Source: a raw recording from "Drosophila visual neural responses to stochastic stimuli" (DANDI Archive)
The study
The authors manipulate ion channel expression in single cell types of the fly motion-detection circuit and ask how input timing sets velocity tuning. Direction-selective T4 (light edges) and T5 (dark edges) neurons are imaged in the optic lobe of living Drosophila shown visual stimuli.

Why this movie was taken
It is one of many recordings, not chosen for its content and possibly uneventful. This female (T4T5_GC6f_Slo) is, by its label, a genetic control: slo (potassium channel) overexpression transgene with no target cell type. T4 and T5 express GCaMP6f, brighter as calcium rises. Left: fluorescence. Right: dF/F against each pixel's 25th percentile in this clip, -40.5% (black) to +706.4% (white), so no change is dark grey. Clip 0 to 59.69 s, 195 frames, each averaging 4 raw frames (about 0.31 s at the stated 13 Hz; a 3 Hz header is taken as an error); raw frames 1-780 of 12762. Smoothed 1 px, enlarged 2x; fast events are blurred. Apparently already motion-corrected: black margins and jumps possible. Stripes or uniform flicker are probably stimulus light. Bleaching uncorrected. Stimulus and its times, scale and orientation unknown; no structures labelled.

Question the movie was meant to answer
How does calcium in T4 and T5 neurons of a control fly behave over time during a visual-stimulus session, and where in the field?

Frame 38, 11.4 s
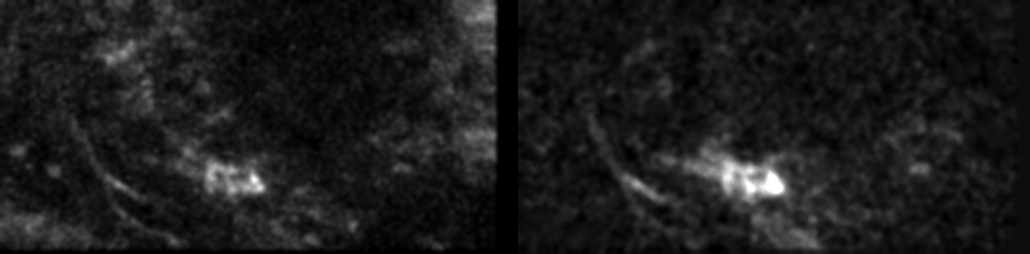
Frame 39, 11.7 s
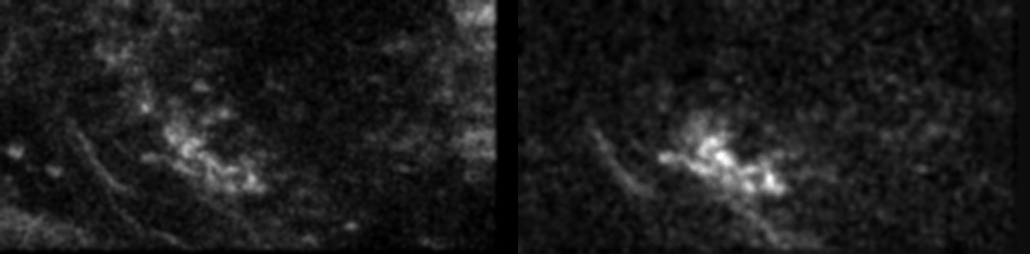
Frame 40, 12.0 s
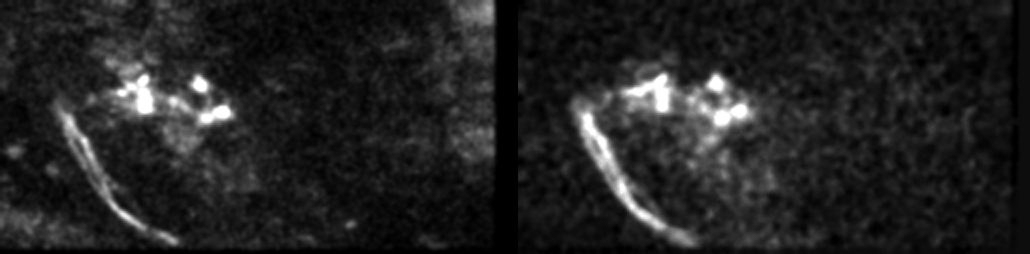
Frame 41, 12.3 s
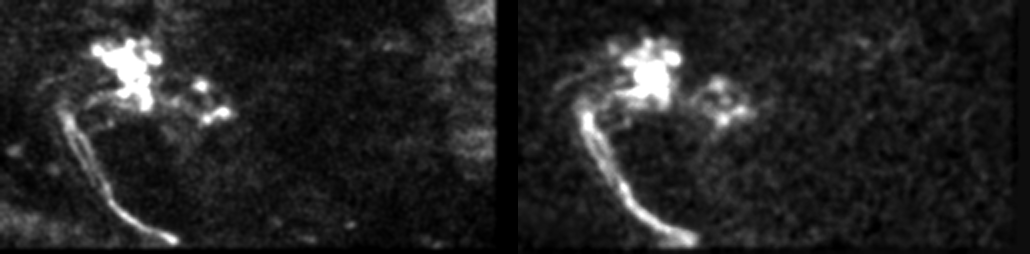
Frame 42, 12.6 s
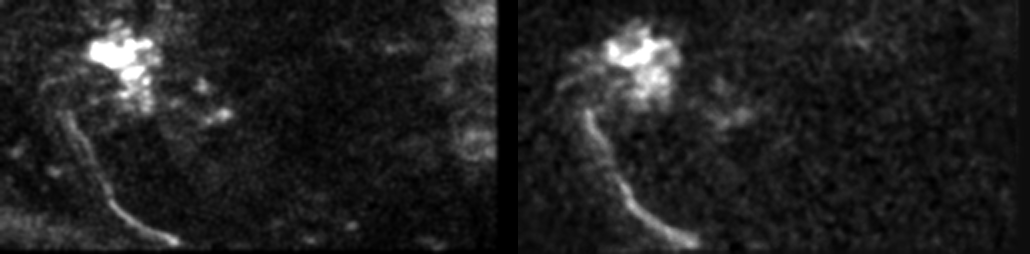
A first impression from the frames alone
Weak, slow activity appears before the front, in the same neurites the sweep later drives hard. Frames: the rod-like patch active at 8.3-10.2 s has nearly the same outline and place as the last-recruited band at 13.2-13.5 s. The spots weakly raised near 9-10 s fire strongly at 12.0 s, and the curved process, raised at 8.3 s, is bright at 12.0-12.3 s. The elongated neurite and round spot are also weakly raised at 32.3 s and strong at 33.8 s, then moderate again at 57.8 s just before the last sweep. The weak phase leads by about 1.5-3 s, under rising stray light, and does not follow the order of the front. Knowledge: a T4 or T5 cell samples only a few neighbouring columns, so a distant edge should not drive it. Inference: this could be a response to global brightening, local motion elsewhere on the screen, wide-field input, or a subset with poor direction selectivity. The notes describe the parts but do not treat them as a recurring precursor; they do not identify the early patch as the last band.

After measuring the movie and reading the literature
Some fly motion neurites respond twice per sweep
In one fly, a few branches of motion-detecting neurons brighten up to a few seconds before a wave of strong activity reaches them, at a time when the screen is already getting brighter, so this is probably an ordinary response to an earlier part of the same stimulus, although the stimulus record needed to prove that is missing.

The decisive tests, stimulus alignment and receptive-field mapping, cannot be run here, so the cause of this signal is untested. What can be counted is limited: 11 of 24 active ROIs had an early phase before the first ON sweep, but only 1 of 10 before the second.

T4 and T5 neurons signal local motion, so a bright edge crossing the screen should produce a travelling band of calcium, as this control fly shows. The first reader noticed neurites lighting up before the band arrived. That is real. The rod-like patch jumps at frame 28, peaks at 34, is near baseline at 40 and jumps again at 41. Its early and late outlines match at r=0.82. The elongated neurite has a weak phase in 3 of 3 light ramps and a strong peak in 2 of 2 complete ones; it exceeds z=5 only during ON ramps. Of the pixels driven hard later, 24% (sweep 1) and 20% (sweep 2) were raised beforehand, against at most 6% and 10% in control windows. OFF sweeps show no such excess.

Several measurements go against the original claim. The rod's early response is not weak and does not clearly recur. The curved process at 8.3 s is mainly a neighbouring strand. The weak phase repeats as a rough pattern but not frame by frame: 0.33 at the matching lag, 0.29 at other pairings. In five other flies, an early phase appeared in 3 of 18 active ROIs in ramp 1 and 0 of 24 in ramp 2, with low power.

The stray light is a partial stimulus clock shared by all six flies. Light rises from about frame 25 in two stages; sweep 1 falls in the second, the early phase in the first. Ramp 3 repeats ramp 1 in light and in sweep pattern (0.72, 0.67). The two ON sweeps run in opposite directions, yet the elongated neurite responds strongly to both, which suggests poor direction selectivity or mixed neurites.

I infer an ordinary response to an earlier part of the stimulus, about 75% likely for the elongated neurite and about even for the rod. Another local edge, brightening, overlapping cells and spontaneous activity remain open. 'A distant edge' is unproven, because edge number, speed and position are unknown. Averaging four frames cannot create the early phase, but a 60 s excerpt can make a coincidence look recurrent.

The nearest work opened, PMC5582866, already shows T4/T5 responses to stationary local flicker; PMC13211874 shows hardly any full-field response in controls. The source paper's text was unavailable.

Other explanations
Shares of the whole, none directly tested:
1. Another local edge or contrast border crosses the receptive field first (about 35%). For: two-stage light ramps; abrupt rod onset. Against: no stimulus record; the rod should repeat in ramp 3.
2. Overlapping neurites or cells with different receptive fields or directions in one ROI (about 20%). For: shown for the curved process; strong elongated-neurite responses to opposite sweeps. Against: fine-scale match r=0.82 for the rod.
3. Local or global brightening drives a subset of cells (about 20%). For: elongated neurite active only in ON ramps; no early pixels above control in OFF ramps. Against: few neurites; the rod mostly fails to repeat; light had risen only about a fifth of its range at frame 28; control T4/T5 hardly respond to full-field flashes (PMC13211874).
4. Spontaneous or state-dependent activity (about 17%). For: rod, and 11 of 24 ROIs in ramp 1 against 1 of 10 in ramp 2. Against: elongated neurite 3 of 3 ON ramps.
5. Long-range or anticipatory input outside the receptive field (about 5%). For: if there were one edge at constant speed, the lead of up to 4 s exceeds the roughly 2 s the sweep takes to cross the imaged field. Against: edge number and speed unknown.
6. Imaging or processing artefact (under 3%). Averaging 4 frames blurs by 0.3 s and cannot make an 11-frame phase with its own fall; the percentile baseline does not affect raw traces; ring subtraction removes stray light. The 60 s excerpt (6% of the recording) can, however, make a chance coincidence look recurrent.

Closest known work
Nearest, PMC5582866 (opened): T4 and T5 respond to stationary flicker in the central column and, less, in the two surrounding rings. Same: responses without motion and from neighbouring columns. Differs: static local spots, no sweep. Left as new: only that, in one fly, the same neurite can show two separate phases seconds apart around one sweep, cause unknown.
PMC13211874 (opened): control T4/T5 hardly respond to full-field flashes; T4 responds strongly to light onset when C2 or C3 is blocked, and null-direction responses rise. Same: non-motion light-onset response. Differs: needs a block; its controls speak against global brightening.
PMC6917495 (opened): T5 voltage responses to static bars and transients at grating appearance. Differs: electrophysiology, controlled local stimuli.
PMC8371135 (opened): T5-input responses to full-field and bar stimuli; background only.
PMC10522332 (not opened): behaviour; related by topic only.
No paper found describing a separate phase seconds before the sweep.

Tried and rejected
- Stray light and drift as the source: rejected.
- Curved process as one neurite active twice: mainly rejected; strands 8 px apart.
- Rod as a recurring precursor: not supported.
- Frame-by-frame repetition of the weak phase at lag 156: not supported (0.33 against 0.29). My earlier statement that its correlation was carried largely by the elongated neurite was also too strong; removing that neurite and the spot lowers it only to 0.23.
- Single quiet-window control (2%): replaced by twelve windows, up to 6% for sweep 1 and 10% for sweep 2.
- Early phase before OFF sweeps: not above control.
- General feature across flies: not supported, low power.
- Weak phase before the stimulus begins: rejected; light already rising in five other flies.
- Early phase following the later path of the front: not seen, agreeing with the first reader.

